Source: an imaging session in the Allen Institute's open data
# Inhibitory neurons of visual cortex before, during and after a seizure-like episode

For 56 minutes, the inhibitory neurons in this mouse's primary visual cortex mostly kept to a routine. A deep group responded to each picture on a screen, a shallow group was active in the pauses, and nearly all grew more active whenever the animal moved. Then the mouse began to rock its running wheel three times a second. A fifth of the cells climbed to their highest activity of the hour, and cells that pictures normally suppressed were excited by them. The rocking turned into hard jerks. A minute after it all began, the circuit fell quiet, then came back in slow waves while the mouse stayed almost motionless.

The sequence looks like a spontaneous seizure and its aftermath. No electrical recording or video was available to confirm this, so I call it "the episode". It is one event in one animal, but the same cells had been watched for nearly an hour beforehand, and each can be compared with its own normal behaviour.

## The circuit and the experiment

Cortical inhibitory neurons come in several families. Parvalbumin cells restrain the cell bodies of excitatory neurons, and somatostatin cells restrain their dendrites. VIP cells, common in the upper layers, inhibit somatostatin cells and are inhibited by them in turn (Millman et al., 2020, eLife). Layer 1, at the surface, holds further types. In this four-month-old male, inhibitory neurons in general carried the calcium indicator jGCaMP8s, so the families were seen together, with no marker to tell them apart.

Eight planes, 26 to 308 µm deep, were imaged about 11 times a second. The tissue slid sideways during the hour, which made cells near the edges appear to fall silent one after another. Leaving out that border, which held about a third of the cells, and four cells seen twice gives 318 neurons. Activity is expressed as percentage change in fluorescence (ΔF/F), and a response is the rise or dip 0.2 to 0.4 s after a picture appears. "Neuropil" means the mesh of labelled axons and dendrites between the cell bodies.

The head-fixed mouse was learning to detect changes. One of eight natural pictures flashed for a quarter of a second, with half a second of grey between flashes. After several repeats the picture changed, and a prompt lick earned water. Before the episode, the mouse caught 115 of 232 changes, with a median delay of 0.48 s, and licked at 9% of comparable repeats. It knew the rule but applied it unevenly.

## The ordinary 56 minutes

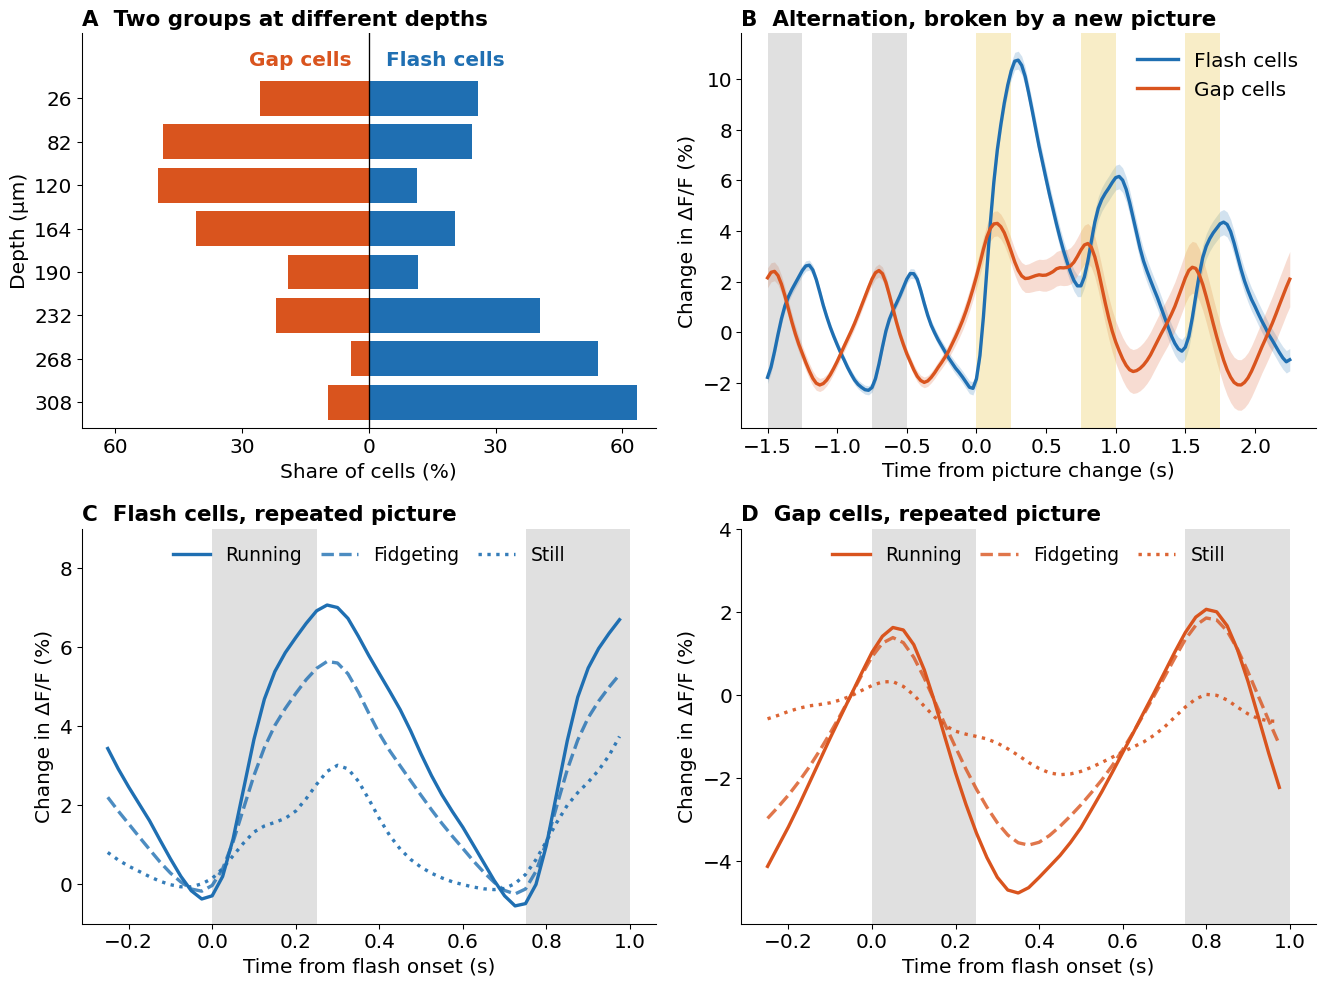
**1. Deep and shallow cells take turns.** A repeated picture reliably excited 107 cells (34%), which I call flash cells. Their fluorescence peaked about 0.3 s after picture onset. Another 87 (27%), the gap cells, climbed during the grey pause, peaked just after the next picture appeared, and sank to a trough at about 0.4 s (panel B; shaded bars mark pictures, yellow after a change). The remaining 124 had no consistent sign. These preferences were stable: cells' responses in alternate stretches of the session correlated at 0.97. The dip belongs to the cells themselves, since it showed in the raw fluorescence of over 90% of gap cells while the neuropil around them brightened.

The groups lay at different depths (panel A). Between 82 and 164 µm, 47% of cells were gap cells and 19% were flash cells. Between 232 and 308 µm, the shares were 11% and 55%. The topmost plane, in layer 1, held about a quarter of each.

In trained mice doing this task, VIP cells ramp up between familiar pictures and are suppressed by them (Garrett et al., 2020, eLife). Many gap cells are therefore probably VIP cells, and the pattern is already present at this training stage. Flash cells are probably mostly parvalbumin and somatostatin cells. The simplest mechanism is that each picture recruits the flash cells, which inhibit the gap cells until the picture goes away. The ramp could be recovery from that inhibition and need not signal expectation.

**2. Movement sets the strength of the alternation and explains much of its fading.** Of the 318 cells, 298 were reliably more active when the mouse moved, and only six were less active. The flash cells' response was 2.4% in stillness, 5.0% during fidgeting and 6.5% during running. The gap cells' dip was 0.9%, 3.0% and 4.1% (panels C and D). Fidgeting thus produced about two thirds of the effect of running. Arousal may matter more than travel, although only the wheel was measured.

From the first quarter of the session to the last, the flash response fell from 5.7% to 3.1%, and the dip shrank from 3.3% to 1.8%. This resembles habituation, but stillness also grew, from 7% to 44% of the time. With movement and picture taken into account, the gap cells showed no decline. A little over a third of the flash cells' decline remained. That remainder could be adaptation, bleaching, or the drift in focus of up to 14 µm.

Locomotion is known to raise activity in all three main families during visual stimulation (Pakan et al., 2016, eLife). Acetylcholine is a likely contributor, because stimulating its source in the basal forebrain activates VIP and layer 1 cells (Alitto and Dan, 2013, Frontiers in Systems Neuroscience).

**3. A changed picture lifts both groups for one flash, whether or not the mouse reports it.** In all, 227 cells (71%) responded more to a change than to the repeat before it, and none responded less; chance would give one or two of each. Flash cells went from 3.8% to 10.0%, and were back at 4.5% on the next flash. Gap cells escaped their usual dip, going from −2.6% to +0.7% and then back to −3.0%. The extra activity reached half its height at 0.10 to 0.11 s in both groups, with no resolvable order and well before the typical lick. A fresh picture probably arrives through synapses that repetition has not yet weakened; if so, one presentation is nearly enough to weaken them.

These cells said little about what the mouse would do. In the first quarter-second, flash cells responded with 10.4% before a correct lick and 9.5% on a miss, a borderline difference. Before 192 mistaken licks at an unchanged picture, they responded with 4.6%, against 3.7% when the mouse held back. That difference survived allowance for movement, picture and time (p = 0.001), but it would pick the lick trial from a pair only 57% of the time. Neither group showed a reliable build-up before the flash once those factors were allowed for. The mouse's misses evidently did not come from a failure of this circuit to register the change.

## The last four minutes

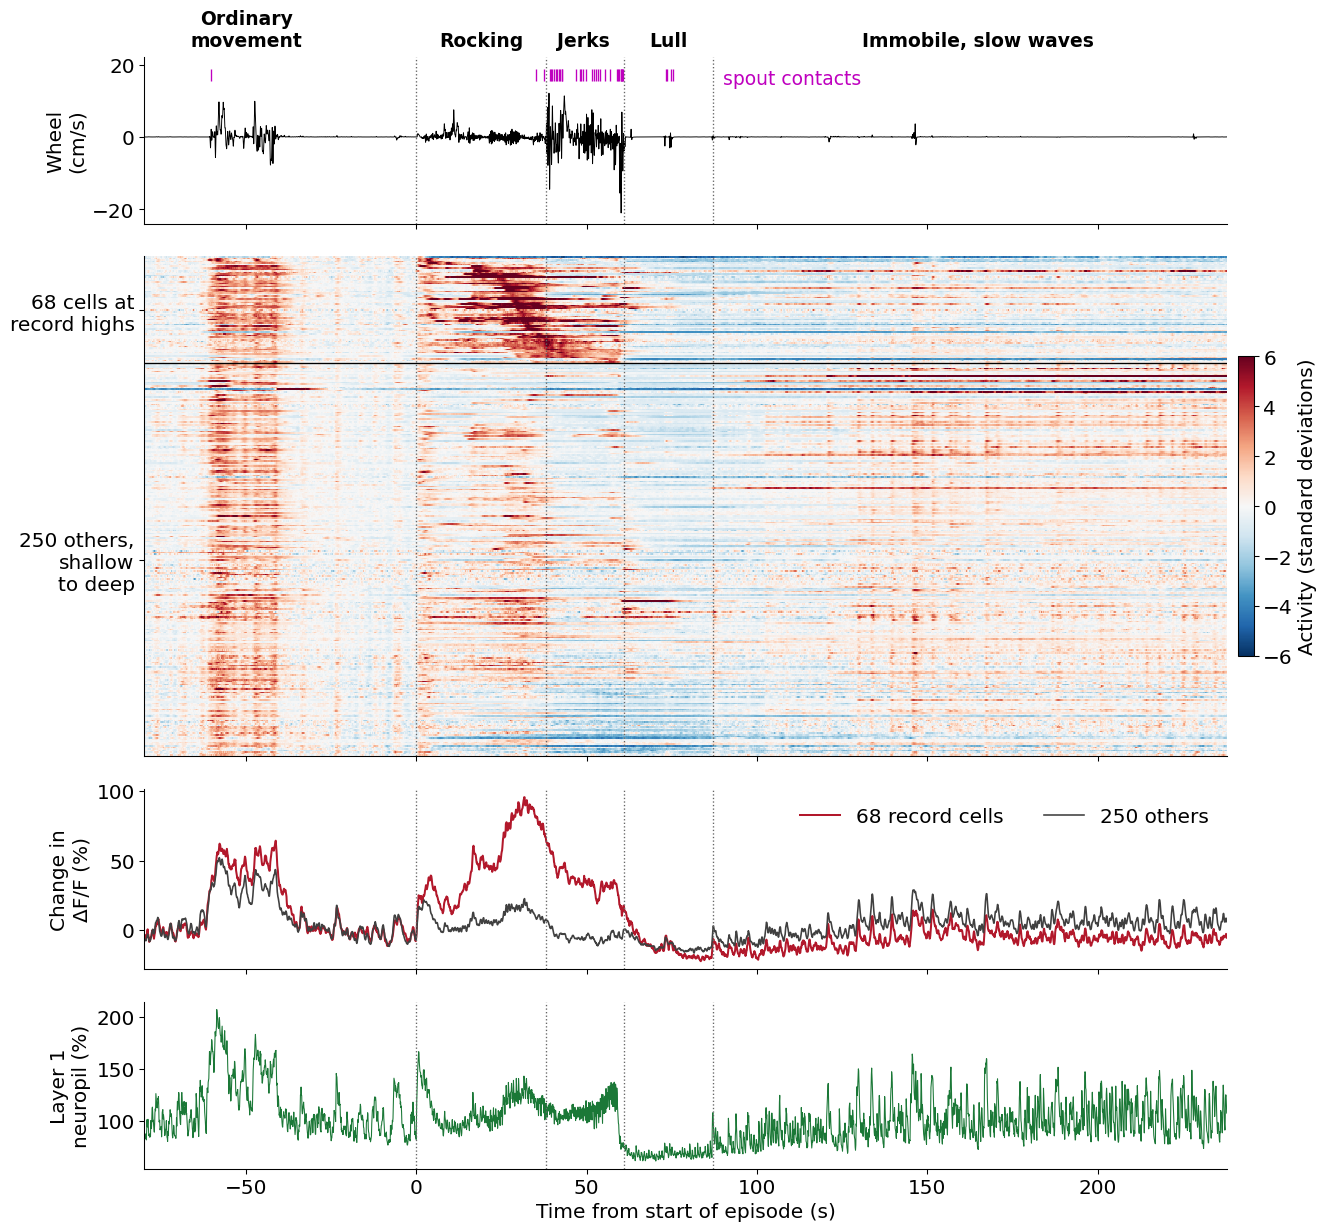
**4. The episode drives a scattered minority of cells to extremes.** It began 56.4 minutes into the task, out of stillness, with a burst of activity much like an ordinary arousal. For 38 s the wheel rocked gently at a little over 3 Hz. For the next 23 s it jerked hard in both directions. The backward strokes added up to 38 cm, where no earlier stretch of that length had exceeded 15 cm. The water spout registered 32 irregular contacts, typically 0.58 s apart, compared with 0.17 s in normal licking.

During this minute, 68 cells (21%) exceeded their highest two-second activity of the whole preceding session, typically by a fifth; about 55 did so with the entire neuropil signal subtracted. A typical earlier minute held the session record for three cells, and the most extreme held it for 39. The median peak of the 68 was 123% ΔF/F, and the largest was 542%. They were spread across the field and all eight depths, and comprised 22 gap cells, 14 flash cells and 32 others. Most peaked between 18 and 41 s, each on its own schedule. Those at 120 µm and deeper peaked at around 30 s, and the 11 in the two shallowest planes at around 40 s. A picture change and a free drop of water at 25 s may have helped to time the surge.

The population as a whole was neither saturated nor synchronised. Its mean peaked at 40%, below the 59% reached earlier in the session. The average correlation between cells over the minute was an unremarkable 0.12, against 0.16 in a typical earlier minute.

What broke down was the link between movement and activity. Ordinary movement raised the same cells by much the same amounts each time: two bouts shortly before the episode matched the usual pattern with correlations of 0.86 and 0.88. The match was 0.33 during the rocking and about 0.1 during the jerks. While the body was jerking, 58% of cells were below their resting level, compared with 3–4% in the ordinary bouts.

In brain slices, parvalbumin and somatostatin cells fire intensely ahead of an advancing seizure and restrain its spread (Parrish et al., 2019, Journal of Physiology). My guess is that this patch of cortex lay outside the core of a seizure, and that the 68 cells were those most exposed to its long-range or neuromodulatory input. Excitatory cells were invisible here, so whether inhibition held them in check is unknown.

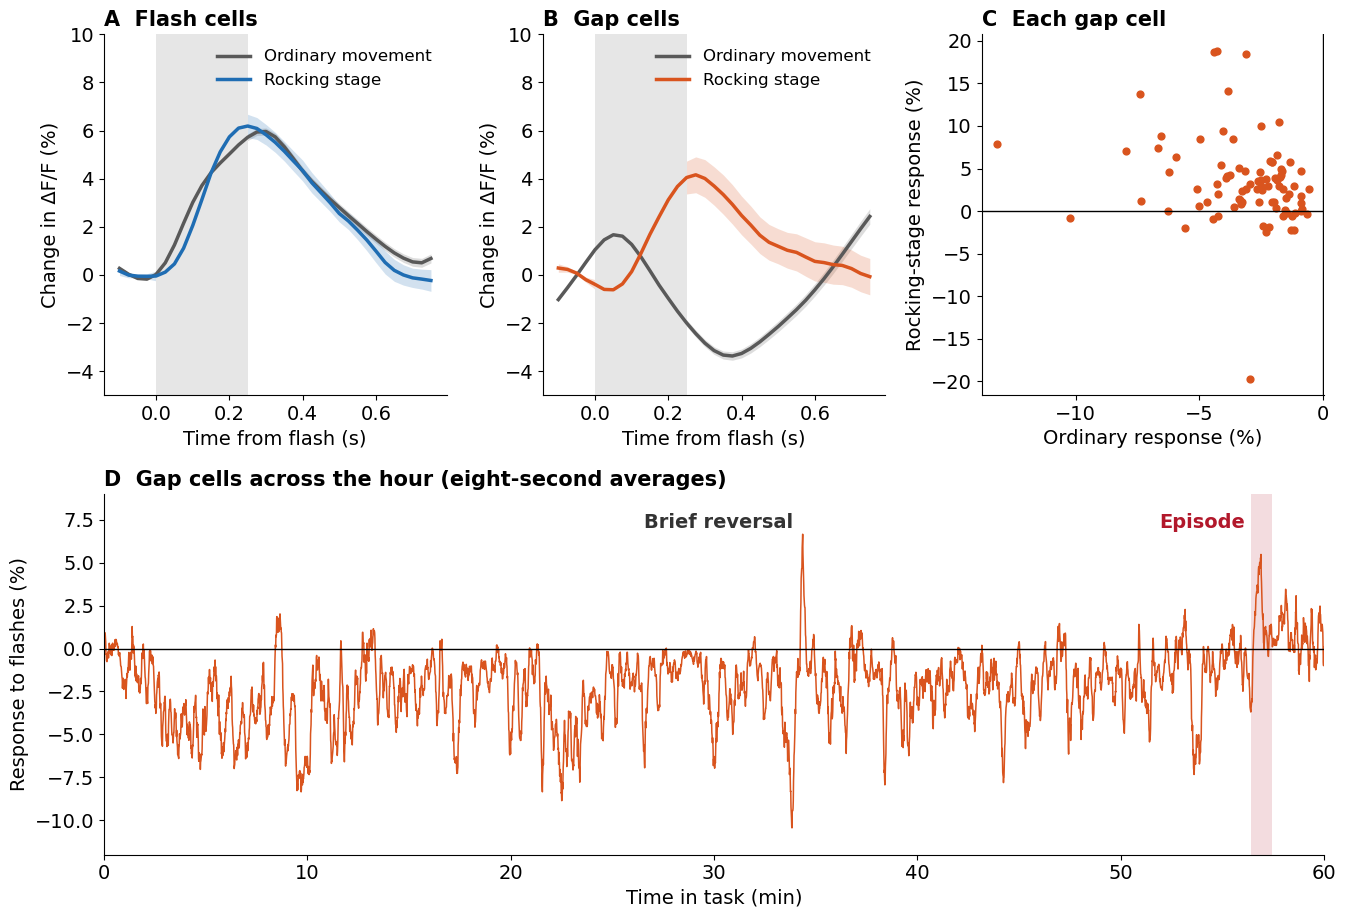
**5. Gap cells reverse their response to pictures.** This was the most unexpected result. During the rocking, the circuit still followed the screen. Flash cells responded with 5.3%, close to their 5.0% during ordinary movement. Gap cells, however, went from a dip of 3.0% to a rise of 3.5%, and lost their ramp in the pause. The response was positive in over 70 of the 87 cells, and the group rose on 34 of 36 repeated flashes. Cells with no usual preference also became excited, by nearly 5%. The groups that normally alternated now rose together.

The reversal was not borrowed from the neuropil, since 64 gap cells still rose with the entire surrounding signal subtracted. Nor did it follow simply from their being active: at matched activity earlier in the session, they dipped by 2.4%. All four pictures shown in this stage lost their suppressive effect, although one produced almost no rise.

It had happened once before. At 34 minutes, during a sudden burst of activity and a few unrewarded licks, gap cells rose by 6.7% to a repeated picture for about eight seconds (panel D). That was at least as strong as any eight seconds of the episode, and it passed without the 3 Hz rhythm or the lull described below. The episode's reversal was therefore unusual for lasting half a minute, not for its size.

During the rocking, the responses also lost their usual picture-specific patterns. A readout trained on earlier activity named the picture on 72% of flashes during movement just before the episode, but on only 23% of the 39 flashes in this stage. Chance is 12.5%.

Gap cells therefore seem to receive visual excitation that inhibition normally hides. This fits their escape from suppression at a picture change, and the finding that novel pictures excite VIP cells (Garrett et al., 2020). One guess is that the balance of their inputs tipped towards excitation, even though the flash cells kept responding. Another is that the eyes or eyelids moved, so that familiar pictures arrived looking new. This session cannot separate the two.

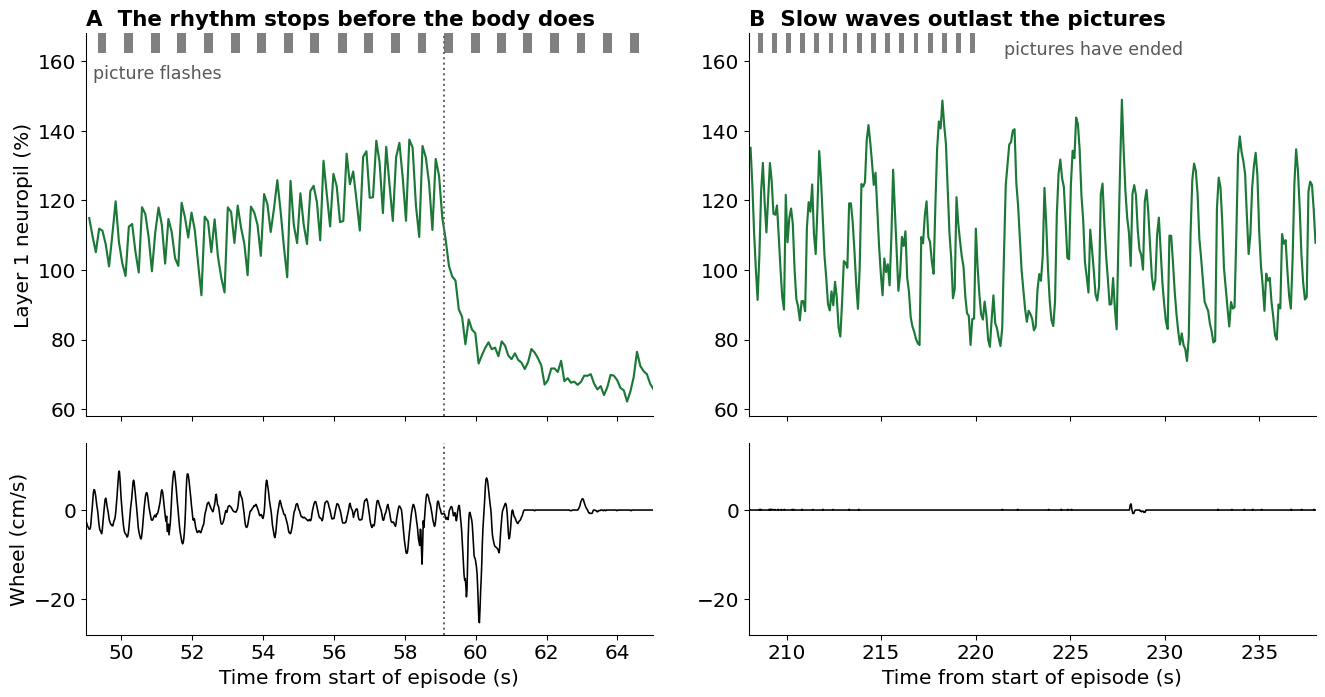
**6. A 3 Hz rhythm builds and stops within a beat.** During the jerks, the flash cells' response shrank to 0.5%. The same picture had drawn 5.3% during ordinary movement, though only 0.6% in stillness, so the loss need not mean that vision was blocked. A rhythm unrelated to the screen, already faintly present late in the rocking, now took over. Over the last 13 s, the layer 1 neuropil pulsed at 3.0 Hz, with nearly three times the amplitude of any earlier spontaneous activity in that band. The pulses were about as large at 232 to 308 µm, where they came 40 to 70 ms earlier.

At 59 s the pulses stopped (panel A). In just over a second, layer 1 fluorescence fell from about 130% of its resting level to 73%. The deep planes faded more slowly, over five to ten seconds.

Shaking of the brain is the obvious rival, and the pulses were partly in step with the wheel. However, the hardest jerk came one second after the last pulse, and the wheel kept moving for two seconds while the layer 1 signal decayed without pulsing. The rhythm is therefore probably neural, with some contribution from motion. My guess is that rhythmic volleys from elsewhere in the brain drove the local inhibitory cells and ceased when a seizure ended. Their route is unknown, since excitatory axons were unlabelled, but the timing does not favour entry through layer 1.

**7. The circuit returns in a different state.** A lull of about 25 s followed. During it, 81% of cells were below their earlier resting level, and the population reached its lowest 20-second average of the session. Changes in blood volume may account for part of this dimming.

Activity then came back as shared waves, typically 1.6 s apart. Spontaneous fluctuations between 0.5 and 2 Hz had twice the power seen in earlier stillness, and the waves continued after the pictures ended (panel B). A handful of cells, all in the three shallowest planes, now reached their highest sustained activity of the session.

Pictures again excited the flash cells, by 3.5%, against 2.3% in stillness just before the episode. But the gap cells' dip, already small in stillness, did not return: they averaged +0.7%, indistinguishable from zero, against −0.6% before. The readout named the picture on about a quarter of flashes, down from half, perhaps partly because the waves masked the responses. Visual drive thus came back before the normal division of labour did, and the recording ended three minutes after the jerks with that division still absent.

The wheel moved less than 5 cm in the final 164 s. From the start of the episode, the mouse answered none of 18 test changes, and it ignored a second free drop of water. It had already missed eight changes in a row beforehand, however, so it may have been sated or drowsy as well.

In awake mice, seizures induced in the hippocampus produce cortical slow waves, reduced cholinergic arousal and poor responding, and the slow waves persist after the seizure ends (Sieu et al., 2024, Cell Reports). A similar loss of arousal could explain the waves here and the missing alternation, which had weakened in stillness all session. The parallel is incomplete, because here the slow waves appeared only afterwards.

## How far the evidence goes

Grooming or struggling could rock the wheel and touch the spout, and sleep could produce slow waves. Neither readily explains the whole sequence of record activity in a minority of cells, a growing rhythm, an abrupt stop and a lull. Drift does not explain it either: the focus moved less than 4 µm across the episode, and the reversal was timed to individual flashes. The reversal is not itself evidence of a seizure, since it also occurred without the rest of the sequence. Against the seizure reading, the cells never showed a massive, synchronous rise, and the dataset's automatic screen for brief epileptic spikes found none. If this was a seizure, it probably never fully took over the imaged cortex.

Its cause is unknown. Some mouse lines that express calcium indicators in excitatory cells show epileptiform activity and occasional seizures (Steinmetz et al., 2017, eNeuro), but that does not establish the same for this line. The episode does mean that the first 56 minutes may describe a seizure-prone cortex.

The first three findings rest on hundreds to thousands of flashes, and the last four on a single event. Together they suggest that being suppressed by a picture is not a fixed property of these shallow inhibitory cells. The suppression deepened with movement, lapsed for one flash when the picture changed, and twice turned into strong excitation: for eight seconds in mid-session, and for half a minute during the episode.

